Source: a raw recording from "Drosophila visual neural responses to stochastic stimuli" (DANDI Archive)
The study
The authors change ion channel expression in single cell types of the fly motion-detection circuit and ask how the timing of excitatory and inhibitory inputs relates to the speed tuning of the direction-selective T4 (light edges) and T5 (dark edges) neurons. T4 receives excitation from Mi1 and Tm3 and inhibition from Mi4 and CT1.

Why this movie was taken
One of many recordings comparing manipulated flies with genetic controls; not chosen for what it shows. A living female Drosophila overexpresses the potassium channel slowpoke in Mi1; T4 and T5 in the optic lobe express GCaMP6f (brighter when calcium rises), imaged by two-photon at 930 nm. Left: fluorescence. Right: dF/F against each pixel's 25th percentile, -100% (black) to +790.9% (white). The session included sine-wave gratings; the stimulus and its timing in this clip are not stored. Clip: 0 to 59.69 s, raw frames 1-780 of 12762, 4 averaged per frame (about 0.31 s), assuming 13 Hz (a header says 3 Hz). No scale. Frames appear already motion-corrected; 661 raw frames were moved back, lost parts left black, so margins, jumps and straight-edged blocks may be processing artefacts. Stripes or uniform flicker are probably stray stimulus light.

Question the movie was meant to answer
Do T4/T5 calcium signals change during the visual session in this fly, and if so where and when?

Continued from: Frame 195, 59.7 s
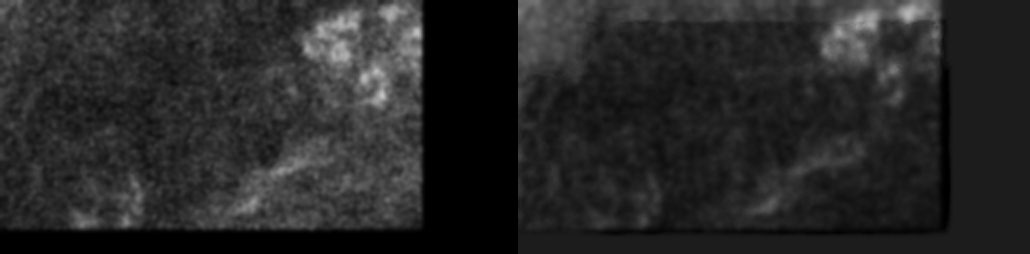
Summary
T4 and T5 neurons compute motion direction. In other work, T4 compares fast excitation from Mi1 and Tm3 with offset, slower inhibition, and T5 does the equivalent for dark edges through other inputs. Extra slowpoke should repolarize Mi1 sooner, altering the excitation reaching T4. GCaMP6f reports the resulting calcium in T4 and T5 together.

Here calcium swept across the T4/T5 neuropil four times, each in about 1.5 to 2 s. Two sweeps ran from the arched-neurite side to the far corner (12.0 to 14.2 and 24.3 to 25.8 s), and two ran back the other way (33.2 to 35.4 and 45.2 to 47.4 s). Each raised about half to two thirds of the neuropil by at least 50%. The neurites were quietest at about 4.5 to 7.5, 28 to 32 and 51 to 56.5 s. More local activity occurred at 9.2 s, in the far-corner group from 22 s, at 49.2 s and from 57 s. Landmarks such as the arched neurite and the parallel fibres mostly kept their places in the imaged window, so most large shifts, including the lasting jump at 30.8 s, are motion-correction errors. Brief real movements did occur, mainly before 9 s.

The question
Yes. T4/T5 calcium changes, most clearly as four sweeps that pass neighbouring cells in order and reverse direction. The stimulus record is missing, but five other flies of the dataset, controls included, are active and quiet at nearly the same times, and several show the same sweep directions. A moving edge, bar or similar pattern is therefore the likely cause. Stray light would not travel across the neuropil or pick out strips. The response never fills all of T4/T5 at once. The dF/F panel is unreliable after 30.8 s, because displaced neurites are compared with another structure's baseline, so raw fluorescence carries this conclusion. T4 and T5 are not separated and responses were not compared in strength with controls, so slowpoke's effect cannot be judged; the sweeps show only that motion responses survive in this fly.

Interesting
First, two adjacent strips prefer opposite directions. Neurites favouring the 12 s sweep over the 33 s one also favoured the 24 s sweep over the 45 s one, and the reverse held for the neighbouring strip. They are probably two lobula plate layers, where T4 and T5 terminals respond to different directions [PMC5047565]. Confidence is high for the selectivity and moderate for the anatomy. Anatomical registration would test it.

Second, the parallel fibres and the compact group below them responded at 25.8 and 45.5 s but hardly at 12 or 33 s. If each pair of sweeps was one edge polarity followed by the other, these may belong mainly to T4 or mainly to T5. Confidence is low. Labelling T4 alone, or matching the sweeps to the stimulus file, would test it.

Third, the far-corner group was active from 22 s, before the second sweep, and again at 49.2 s without a sweep, and these episodes were not clearly shared by the other flies. They could be spontaneous calcium, a response to part of the stimulus or a small depth change. Confidence is low. A calcium-insensitive red marker in the same cells would separate calcium from movement.

